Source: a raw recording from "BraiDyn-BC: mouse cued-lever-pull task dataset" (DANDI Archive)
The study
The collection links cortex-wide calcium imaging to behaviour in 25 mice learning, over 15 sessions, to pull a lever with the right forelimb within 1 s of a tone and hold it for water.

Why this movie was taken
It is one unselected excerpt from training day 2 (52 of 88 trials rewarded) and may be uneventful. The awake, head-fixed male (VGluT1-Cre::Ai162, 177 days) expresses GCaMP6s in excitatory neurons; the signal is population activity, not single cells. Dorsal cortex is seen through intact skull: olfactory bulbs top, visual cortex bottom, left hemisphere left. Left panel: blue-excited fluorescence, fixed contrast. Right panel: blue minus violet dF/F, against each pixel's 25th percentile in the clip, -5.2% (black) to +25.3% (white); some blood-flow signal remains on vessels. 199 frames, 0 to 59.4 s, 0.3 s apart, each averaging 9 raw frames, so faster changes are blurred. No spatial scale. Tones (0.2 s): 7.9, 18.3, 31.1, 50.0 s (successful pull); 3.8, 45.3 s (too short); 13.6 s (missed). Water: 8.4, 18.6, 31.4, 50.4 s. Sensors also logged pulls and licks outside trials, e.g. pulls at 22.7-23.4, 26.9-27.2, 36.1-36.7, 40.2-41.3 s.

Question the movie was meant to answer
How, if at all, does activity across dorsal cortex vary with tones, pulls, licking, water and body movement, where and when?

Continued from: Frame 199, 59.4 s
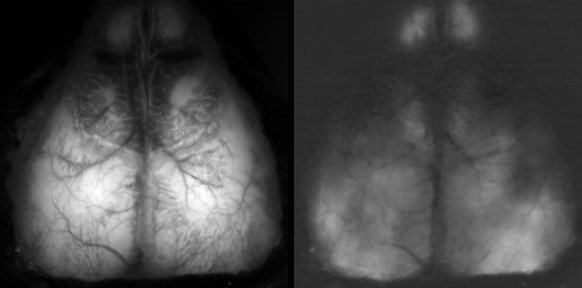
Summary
Excitatory neurons across the mouse's dorsal cortex repeatedly switched between brief, broad activation and low states, which GCaMP6s reports as slowed, pooled calcium signals. Frontal-motor and lateral somatosensory cortex usually rose on both sides together. All 15 logged licking bouts came with a frontal peak of 7-16%: in rewarded trials (8.7, 19.2, 31.8, 50.7 s), short-pull trials (4.5, 45.9 s), a missed tone (14.4 s), uncued pulls (22.8, 27.3, 36.6, 41.1, 54.3, 58.5 s) and licks without a pull (16.2, 43.8 s). Bursts also arose with no logged pull or lick at 0.0, 29.4 and 49.2 s.

Limb-trunk/parietal cortex often peaked 0.3-1 s after frontal cortex (5.1, 32.7, 46.5 s), perhaps carrying somatosensory feedback, but stayed low in the sharp bursts at 22.8, 49.2 and 54.3 s. Visual cortex often outlasted frontal cortex (6.0, 12.0, 47.4, 59.4 s) but led it at 27.0 s. Deep troughs followed many bursts, the widest at 55.5 s; the violet-excited reference, inferred from the two panels, was mostly not lowered with them, so reduced firing is the likelier main cause outside visual cortex. The olfactory bulbs rose and fell after the cortex, about 0.6 s behind limb-trunk cortex (r = 0.79).

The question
Largely yes for licking and body movement, not resolved for tone and water. Frontal cortex climbed from about 1% to 9% within 0.6 s around lick onset, on average, and limb-trunk activity tracked the load sensor closely (r = 0.88 across 2 s bins; frontal 0.74, visual 0.54). The frontal rise preceded the logged pull at 4.2 and 45.6 s and needed none at 14.4 and 16.2 s, so it belongs to licking or arousal more than to the lever. No separate tone response appeared: frontal cortex was still near or below baseline at 8.1 and 50.1 s, just after tones, and otherwise licking began too soon to separate them. Water fell within movement already under way. Left forelimb cortex never showed a clear advantage; frontal signal was often stronger on the right (14.4, 19.2, 31.8 s). Sinus and vein brightening accompanied most lick and pull onsets, so some blood-flow signal is mixed in.

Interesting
1. Paired limb-trunk/parietal territories stay low while frontal and visual cortex surge (22.8, 49.2, 54.3 s). Because they otherwise follow body movement so closely, these bursts may simply occur with little limb or trunk motion; local inhibition is an alternative. The pattern is clear; its cause is uncertain. Map these areas by limb stimulation, film the limbs, and record spikes and interneurons there.

2. The 49.2 s burst exceeded the top of the dF/F scale in left visual cortex while the mouse was nearly still and neither licking nor pulling. The violet reference hardly moved in frontal or right visual cortex, so I am fairly confident it is mainly neuronal. Eye movement, lateralised visual input or spontaneous synchrony could drive it; brief large discharges are known in some other GCaMP6 lines [PMC5604087]. Combine eye tracking, darkness sessions and local field potentials.

3. The bulbs are dark at burst onset yet bright as frontal activity wanes (6.0, 42.0, 59.4 s), a delayed coupling also present in a resting session of this mouse. Sniffing after movement may set their output. The delay is fairly certain, the cause a guess. Record respiration and block the nostrils in turn.

